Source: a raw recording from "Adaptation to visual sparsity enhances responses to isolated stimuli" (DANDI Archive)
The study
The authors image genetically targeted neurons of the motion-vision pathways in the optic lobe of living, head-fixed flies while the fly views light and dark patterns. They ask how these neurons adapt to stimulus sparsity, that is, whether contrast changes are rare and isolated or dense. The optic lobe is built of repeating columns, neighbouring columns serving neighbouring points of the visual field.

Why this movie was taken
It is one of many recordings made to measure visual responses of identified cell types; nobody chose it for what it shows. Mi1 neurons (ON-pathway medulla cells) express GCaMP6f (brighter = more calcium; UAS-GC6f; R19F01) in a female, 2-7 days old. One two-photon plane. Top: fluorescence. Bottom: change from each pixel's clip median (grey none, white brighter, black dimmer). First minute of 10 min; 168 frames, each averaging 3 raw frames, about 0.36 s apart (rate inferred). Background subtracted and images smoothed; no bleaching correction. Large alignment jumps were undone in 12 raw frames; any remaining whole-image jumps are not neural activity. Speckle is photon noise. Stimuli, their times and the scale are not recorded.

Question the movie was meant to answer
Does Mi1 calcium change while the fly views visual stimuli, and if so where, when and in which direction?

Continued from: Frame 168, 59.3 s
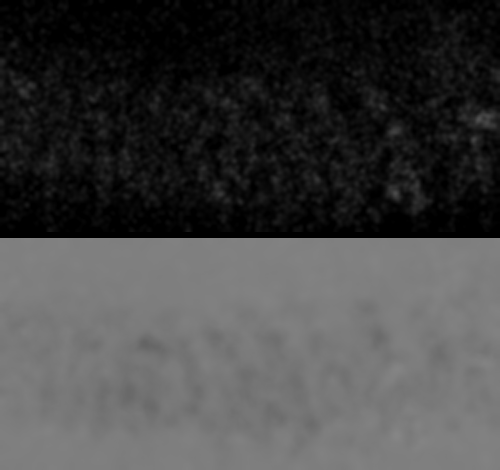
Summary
Mi1 cells carry brightening signals down medulla columns. From other work, light reduces L1 glutamate release, which frees Mi1 to depolarise and excite T4, although ON responses survive when the glutamate-gated channel is removed from Mi1 alone and GABA receptors also contribute [PMC6845231]. Here whole columns rose and fell together at both arbor depths. Scattered columns were active until about 3.2 s. Then the whole row pulsed seven times about 2 s apart (3.9, 5.7, 7.8, 9.9, 11.7, 13.8, 16.0 s), as if to repeated flashes. Quiet (17.0–22.7 s) ended in a row-wide plateau from 23.4 s, followed by a wave from the lagging to the leading end (26.5–27.6 s). Single columns returned at 34.1–35.9 s, then another row-wide plateau. Waves ran the other way at 37.6–38.7 and 45.0–46.2 s, with a single row-wide pulse at 40 s between them. A third plateau (52.5–54.3 s) led to a wave from lagging to leading again (55.0–56.4 s). The cells ended quiet.

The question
Yes, with limits. Mi1 calcium clearly changes, mainly as rises in whole columns; the flat lows (17.0–22.7, 29.8–32, 41.5–43.7 s) look like rest, because frequent activity lifts the median. Rises are row-wide and regular (3.9–16.0 s), row-wide and sustained (24, 37, 53 s), local (34.1–35.9 s) or ordered along the row. Arbors brighten and fade in place while neighbours do otherwise, so neither bleaching nor movement explains the main changes; misalignment briefly blurs 16.3–17.8 s and jolts 51.5 s. Two other flies show nearly the same time course (correlations 0.87 and 0.79 after shifts of 0.4–0.7 s), including the beat and all four wave directions. Shared visual drive is therefore very likely. Without stimulus times, the movie cannot say which light caused which event or test adaptation to sparsity. The later pulses are about a third smaller than the first in two of the three flies, which may be rapid adaptation or a different first stimulus.

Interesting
First, four waves cross the row, two each way, each in 1.1–1.4 s. A bright edge or bar moving either way could produce this, with Mi1 supplying the timing T4 needs. I am confident of the order, less so of the cause. Mapping receptive fields, then moving edges both ways, with darkness as control, would test it.

Second, the outermost leading columns behave apart from their neighbours: near or below median beside active ones (46.5, 56.8 s), and active beside quiet ones (26.6, 55.4 s). This could mark a stimulus border, surround inhibition or brief adaptation. The border is clear, its cause uncertain; small spots and annuli centred on those columns would separate these.

Third, at a given place along the row the two depths peak 0.1–0.2 s apart in the waves: lower varicosities first near 27 and 45 s, upper arbors first near 38 and 56 s. The order does not follow wave direction, so a fixed conduction delay down the cell is unlikely. An oblique plane cutting different columns, with edges moving in four directions, could explain it. My confidence is low, because the lags are below the frame interval; sparse labelling with fast volumetric imaging would decide.

